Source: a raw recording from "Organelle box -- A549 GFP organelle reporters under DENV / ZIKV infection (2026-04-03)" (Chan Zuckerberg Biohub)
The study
Live A549 human lung adenocarcinoma cells, each well carrying one GFP-tagged organelle marker, were imaged in 3D on a spinning-disk confocal in two uninfected wells, one Dengue-virus well and one Zika-virus well.

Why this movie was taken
It is one of 9 Zika fields (well D2) with this marker, part of a collection for comparing organelles and cell shape with and without virus; it was not picked for an event. Left: GFP-tagged NCLN, marking the endoplasmic reticulum, as a maximum projection that may not span the whole cell depth (gamma 0.7; the brightest parts can saturate). Right: label-free phase of the same field, one plane, reconstructed from brightfield. Four frames, at 0, 6, 12 and 18 h after the first; 0.352 µm per pixel. Virus was added a few hours before filming; exact time and dose are not given. No channel shows which cells are infected. Cells can move, divide or detach unseen between frames. Bleaching, drift and focus are uncorrected. Fields of one well may overlap and are not independent replicates.

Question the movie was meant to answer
Do the ER marker's distribution and brightness, or the cells' shape and number, change over 18 h in the Zika-virus well, and how does this compare with uninfected wells?

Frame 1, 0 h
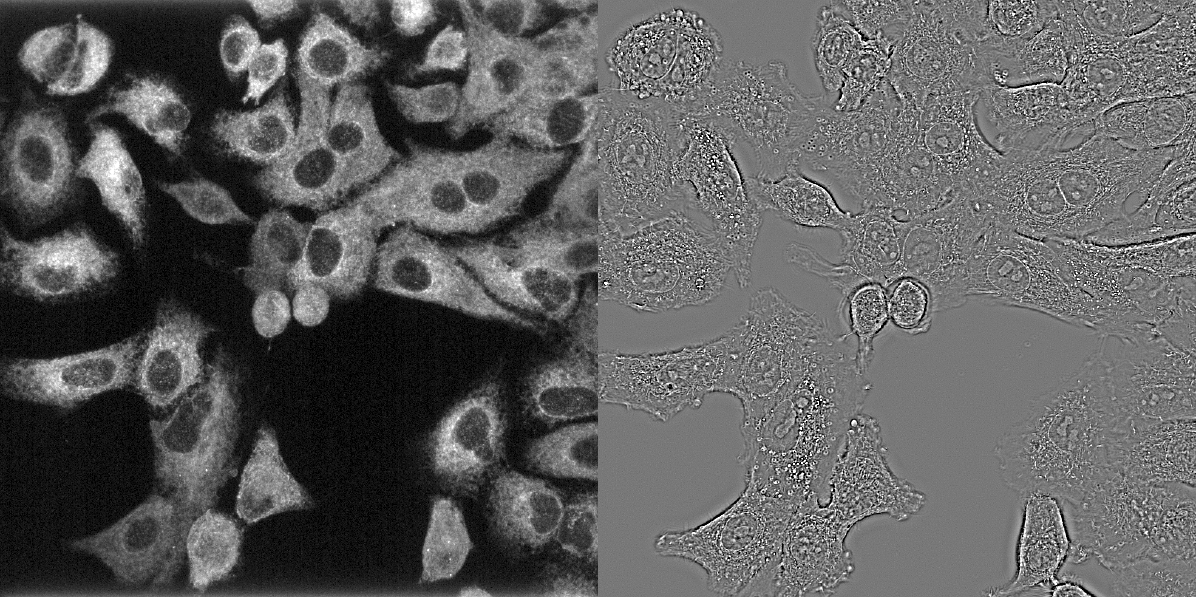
These A549 cells are lung epithelial tumour cells carrying GFP-tagged NCLN (nicalin), a membrane protein of the endoplasmic reticulum. In other work, nicalin partners NOMO and TMEM147 at the translocon, which helps insert multi-spanning membrane proteins. Zika depends on this same organelle: its genome is translated into one polyprotein threaded through the ER membrane, and its RNA is copied in pockets of that membrane. In other infected cells the ER gathers beside the nucleus, and some cells swell, vacuolate or die. The experiment asks whether NCLN's distribution or the cells themselves shift over 18 h.

Virus has been present for a few hours, but the ER in most cells still looks ordinary. NCLN fills the cytoplasm as a fine mesh, often densest around the nucleus, traces the nuclear envelope in several cells and thins toward the spread edges, while nuclei stay dark. Cells differ in brightness, probably through thickness and expression. The patchy sheet leaves open ground for migration and growth. Two small, rounded neighbours at its margin are probably recent daughters, though detaching or stressed cells could look alike. One spread cell appears binucleate. No ER collapse or widespread vacuolation is evident, and infection cannot be assigned to any cell.

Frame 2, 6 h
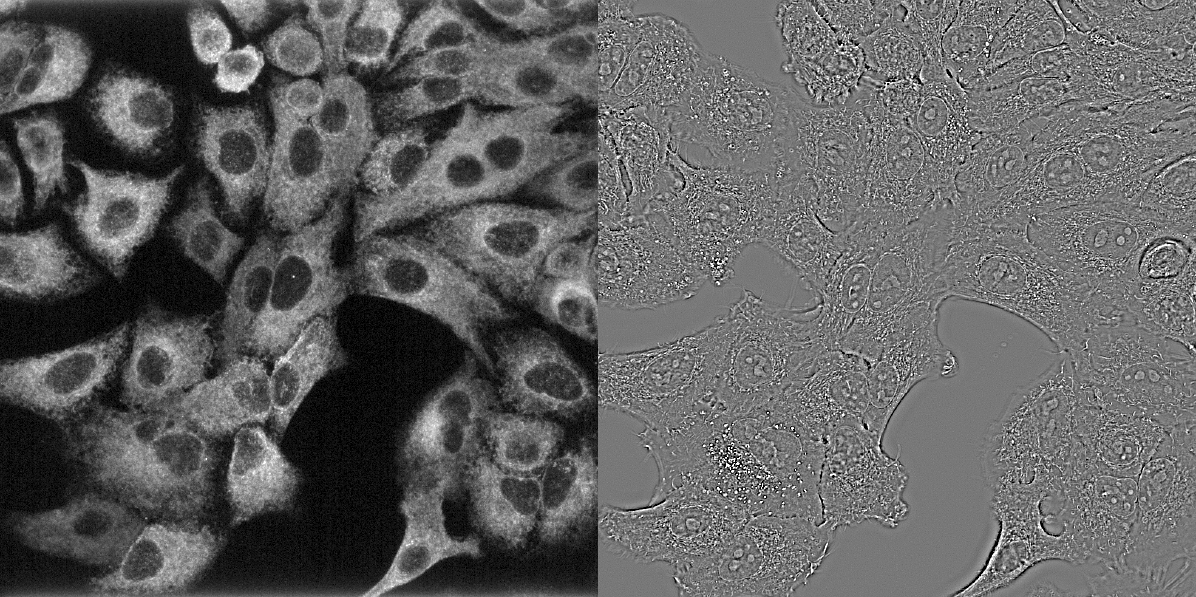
The cells are mainly spreading and joining up, but in one lower-right cell the ER is already gathering. Its NCLN has concentrated into a bright, soft-edged patch beside a two-lobed nucleus, about three times brighter than its surroundings, whereas at 0 h NCLN was only mildly denser there. A right-edge cell also carries a bright NCLN cap around its nucleus. Early virus-driven ER clustering could explain both, and so could thickness or a polarized ER; no cell shows open ER injury.

The two rounded neighbours have left the margin, and two flattened cells with adjoining nuclei now lie just below. They are probably the same pair, re-adhered after division, which favours daughters over dying cells, though six unseen hours prevent certainty. With neighbouring cells, they bridge the gap between the upper sheet and lower group. Migration and spreading take NCLN-bearing cells from about 53% to 63% of the field. The binucleate cell persists, so it is probably stable rather than mid-division.

Elsewhere NCLN keeps its fine mesh. Its mean level falls about 7%, much as in three uninfected fields, so spreading or bleaching explains it better than virus. A bright, compact pair at the upper margin has not spread, so its state is unclear. The lower cell with dim NCLN keeps its dense phase granules, which could be lipid droplets, lysosomes or stress vacuoles.

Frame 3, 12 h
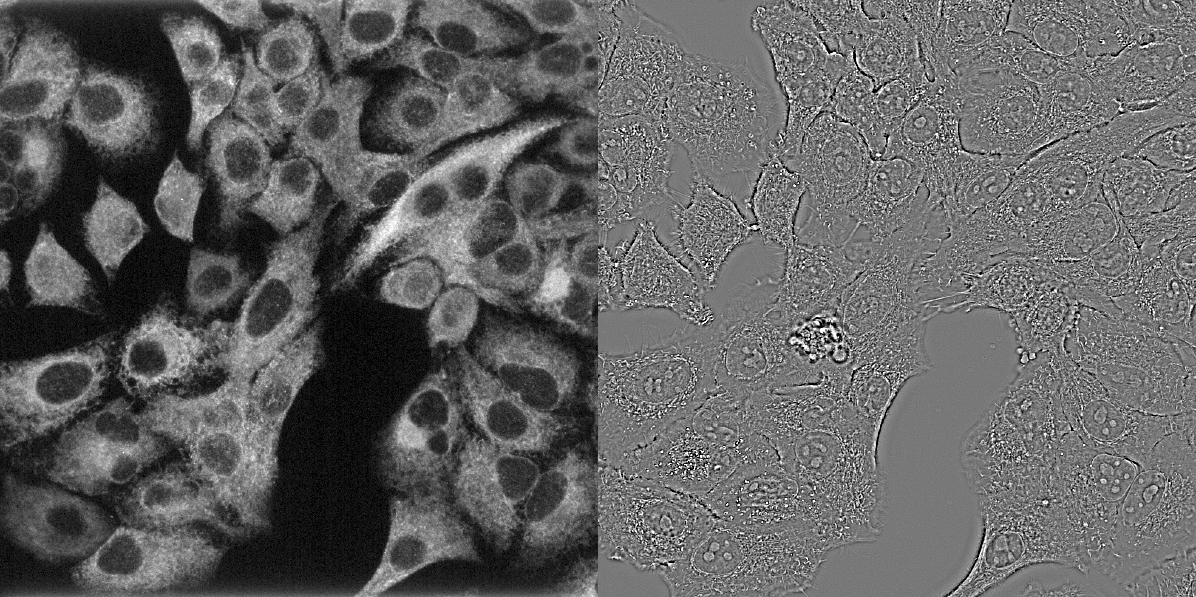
ER reorganization is now distinct in a few cells, while most keep the ordinary mesh. At the left edge, right edge and lower right, a compact NCLN mass roughly 10 µm across sits beside or indenting the nucleus, about 2.6 to 3 times brighter than the surrounding cytoplasm. The lower-right mass has tightened from the soft patch seen there at 6 h. In one left-hand cell NCLN has drawn in around the nucleus and the outer network is coarse and riddled with dark holes. In other work, Zika concentrates ER into perinuclear replication compartments of 50 to 300 µm² (PMC10754076), and in A549 its replication vesicles cluster on one side of the nucleus (PMC13288479). Three uninfected fields at this time lack such sharply bounded masses, which favours a viral cause, although infection is unmarked.

A clump of phase-dense vesicles with little NCLN now sits beside the central large-nucleated cell, whose dimmer neighbour is no longer recognizable there. A cell has probably died and fragmented, but the neighbour may instead be the small dim cell close by, and debris could have drifted in.

Growth continues: the compact upper-margin pair has lengthened and flattened, favouring daughters, and two small cells by the central gap may be new ones. The binucleate cell persists, drawn out at an angle with one bright flank, while NCLN around its nuclei is unchanged, so that flank has probably just thickened. Several left-hand cells are also more compact, with ER veiling their nuclei.

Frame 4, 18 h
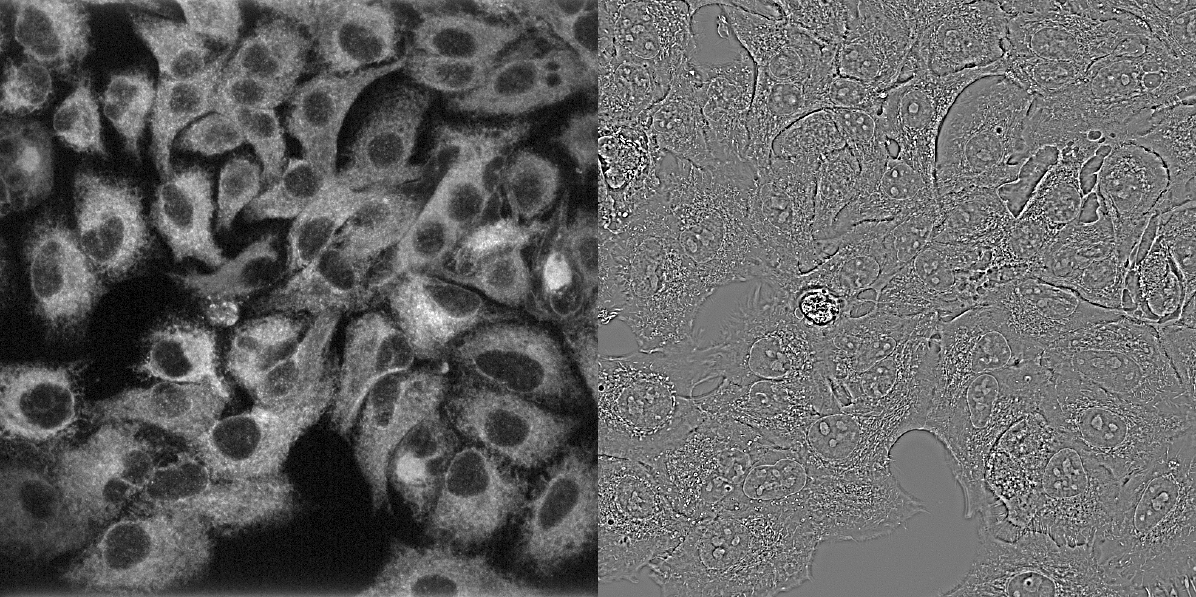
The sheet keeps closing while a few cells deteriorate. Cells from both sides now meet across the central gap, leaving bare ground mainly below, and NCLN-bearing cells cover about 71% of the field. The two small rounded cells there are gone. A bright, spread cell now lies where they stood and two elongated, adjoining cells lie just below; the pair has probably flattened into some of these, but which is uncertain. Flat cells with clear nuclei now occupy the left-hand area where compact ones stood, so that compaction was probably reversible.

Compact NCLN masses persist in at least three cells, at the left edge, right edge and lower right, and stand three to four times above the surrounding NCLN. Their phase texture is now coarsely granular, and the right-hand cell is narrow with gaps around it. ER clustering with granularity and retraction fits Zika infection, since another field of this well gains many such masses by 18 h. Three uninfected fields show only broader one-sided NCLN accumulations and no such tight masses. General stress could still contribute, because no infection marker is present.

The hole-riddled cell appears to persist, with denser NCLN beside its nucleus and less outer network. Nearby, the vesicle clump has probably condensed into a round, NCLN-bearing remnant, supporting cell death. The binucleate cell has lost its bright flank and is dimmer around its nuclei, yet it is narrower across them, about 18 µm against 30 µm at 0 h, so simple spreading does not explain the dimming. Most cells keep ordinary mesh.

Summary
These A549 cells use the ER to make and fold membrane proteins. NCLN marks that network, which Zika also needs for making its polyprotein and copying its RNA. At 0 h most cells have an ordinary NCLN mesh around dark nuclei, and the sheet is patchy. By 6 h the cells have spread and joined up, two rounded neighbours have probably flattened as daughters, and one lower-right cell already gathers NCLN beside a two-lobed nucleus. By 12 h at least three cells hold a compact NCLN mass against the nucleus, and one left-hand cell has a coarse, hole-riddled network. A phase-dense vesicle clump has appeared near the centre. By 18 h similar masses remain in the same three areas, with coarse granularity in phase, and the clump has probably become a round remnant of a dead cell. Meanwhile cells meet across the central gap. Growth and migration therefore continue alongside local ER clustering, which is probably viral but not proven so.

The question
Partly answered. NCLN distribution changes in a few cells, starting by 6 h and clearest at 12 and 18 h: it concentrates into juxtanuclear masses of roughly 55 to 90 µm², while most cells keep the mesh. In other work, Zika gathers ER into perinuclear replication compartments of 50 to 300 µm² (PMC10754076), and its replication vesicles cluster on one side of the nucleus in A549 (PMC13288479). Another field of this well gains many such masses, a third shows few, and three uninfected fields from two wells show only broader one-sided accumulations. Mean NCLN brightness falls about 12% over 18 h, against 13 to 20% in the uninfected fields, so the decline is not virus-specific. NCLN-bearing cells spread from about 53% to 71% of the field; the uninfected fields also fill in, by 14 to 20 percentage points, so there is no sign of arrested growth. Loss is limited to one probable death. Six fields, one Zika well and unmarked infection make this suggestive; counting masses per cell blind across all wells would test it.

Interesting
1. The lower-right cell's nucleus is already two-lobed at 6 h beside a soft NCLN patch, and is indented around a tighter mass at 12 and 18 h. A growing replication compartment could press on the nucleus, or an already lobed nucleus could simply leave room for ER; uninfected cells also have some lobed nuclei. Fairly sure of the deformation, unsure of the cause. Film more often, then stain for dsRNA, NS3 and lamin.

2. The binucleate cell keeps two nuclei for 18 h, being drawn out with one bright flank at 12 h and narrower and dimmer by 18 h. It may be a stable product of failed cytokinesis or fusion. An uninfected field also holds a binucleate cell throughout, so virus need not be involved. Fairly sure of persistence, unsure of origin. Film every few minutes with membrane and DNA markers.

3. The granular lower-left cell has a small dark body beside its nucleus at 6 h, and several nuclear lobes or small nuclei at 12 h, with a similar counterpart at 18 h. Faulty chromosome segregation could explain this, and so could vacuoles excluding NCLN. Similar lobed or fragmented nuclei occur in an uninfected field, so it may be common in A549. Low confidence. A DNA dye would separate these.

